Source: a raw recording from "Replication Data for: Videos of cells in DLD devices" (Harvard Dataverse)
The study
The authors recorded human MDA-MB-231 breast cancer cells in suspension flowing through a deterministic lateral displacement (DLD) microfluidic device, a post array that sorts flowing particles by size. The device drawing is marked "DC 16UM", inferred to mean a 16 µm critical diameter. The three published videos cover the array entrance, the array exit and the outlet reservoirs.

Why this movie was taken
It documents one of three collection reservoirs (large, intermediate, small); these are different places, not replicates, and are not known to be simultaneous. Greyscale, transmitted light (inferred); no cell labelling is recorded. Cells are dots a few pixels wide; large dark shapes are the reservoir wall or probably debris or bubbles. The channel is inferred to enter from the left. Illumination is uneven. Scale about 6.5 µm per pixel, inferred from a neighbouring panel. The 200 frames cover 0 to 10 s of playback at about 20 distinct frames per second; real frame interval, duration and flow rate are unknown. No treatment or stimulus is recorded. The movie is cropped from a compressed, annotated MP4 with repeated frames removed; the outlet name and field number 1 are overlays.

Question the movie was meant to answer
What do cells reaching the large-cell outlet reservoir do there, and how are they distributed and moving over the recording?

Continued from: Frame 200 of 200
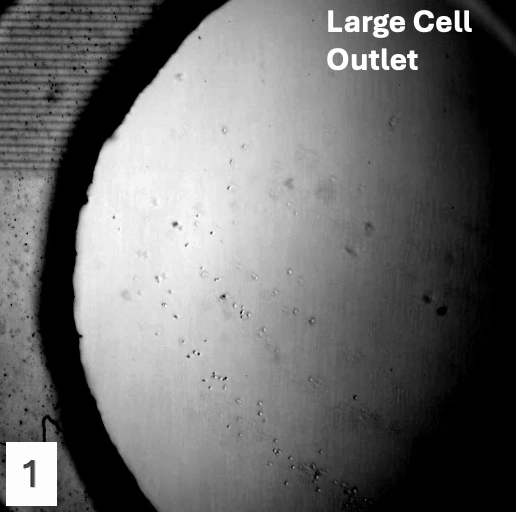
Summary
MDA-MB-231 cells, detached and presumably rounded, enter the collection well as passengers of a stream that slows and fans out. They arrive singly and in small groups from the inlet-side upper wall, for example by frames 118 (about 6 s of playback) and 147 (7.3 s), no more unevenly than chance would give. Most sharpen from blurs as they slow and then, deeper in the upper well, blur again, so they probably pass once through focus, in a direction this movie cannot resolve. Neighbours at different speeds suggest vertical shear. One early arrival falls from roughly 1.8 to 0.5 pixels per frame between the first interval (frames 1–42) and the last (147–200).

Lower-trail cells hold about 0.1 pixels per frame throughout, so a general loss of flow does not explain that slowing; position does. The trail is therefore not firmly attached: its cells drift two to five cell widths by frame 200. Likewise, the large dark body on the far side separates into a stationary part and a slowly drifting one. In the upper well, a large blurred body drifts across a fixed patch (frames 81–118) and leaves it. One arriving group loosens by frame 104, and a close crossing separates by frame 147.

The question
The movie answers it partly. Cells reaching this reservoir decelerate, spread and keep drifting; none shows convincing crawling or spreading on a surface. Those visible occupy mainly the inlet-side half, as singles and loose groups, with a denser trail along the lower well (frames 1 and 200); the far side is too dark to judge. Movement is fastest near the inlet, intermediate mid-well and slowest in the trail (compare frames 1, 42, 90, 147 and 200). Separation at frames 104–147 argues against firm sticking in those cases, while the final overlap at frame 200 is unresolved. No arrival is seen joining the trail. True speed, settling, viability and cell identity remain unanswered. So does purity: dark cores here are about 16 µm wide, against 14 and 13 µm in the intermediate and small reservoirs, the expected order, but the differences are under half a pixel and depend on focus.

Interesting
1. Upper-well bodies pass through focus while mid-well groups and the trail keep their sharpness for all 200 frames. The first are probably rising or sinking and the second holding their height, though a tilted well is possible. The contrast is clear, its cause uncertain. Test: z-stacks or holographic tracking, with beads of known density.

2. The trail keeps its arrangement and nearly constant speed. Its cells may roll along the floor or ride a slow streamline; I am fairly sure of the drift, but not of the mechanism. Test: height-resolved tracking, then stopping the flow to see whether the cells halt, sink or begin to attach.

3. Mid-well groups stay together but change shape. In one triangle, two cells 13 pixels apart along the flow end 7 apart; in the foursome, a gap across the flow widens from about 4 to 7 pixels. A slowing, spreading stream does this to unattached neighbours. Touching pairs could still cohere weakly, although this line lacks classical cadherins [PMC2656544]. Confidence in cohesion is low. Test: stain membranes and nuclei, apply a gentle shear pulse, and compare groups with and without DNase, since DNA from dead cells can glue suspensions.

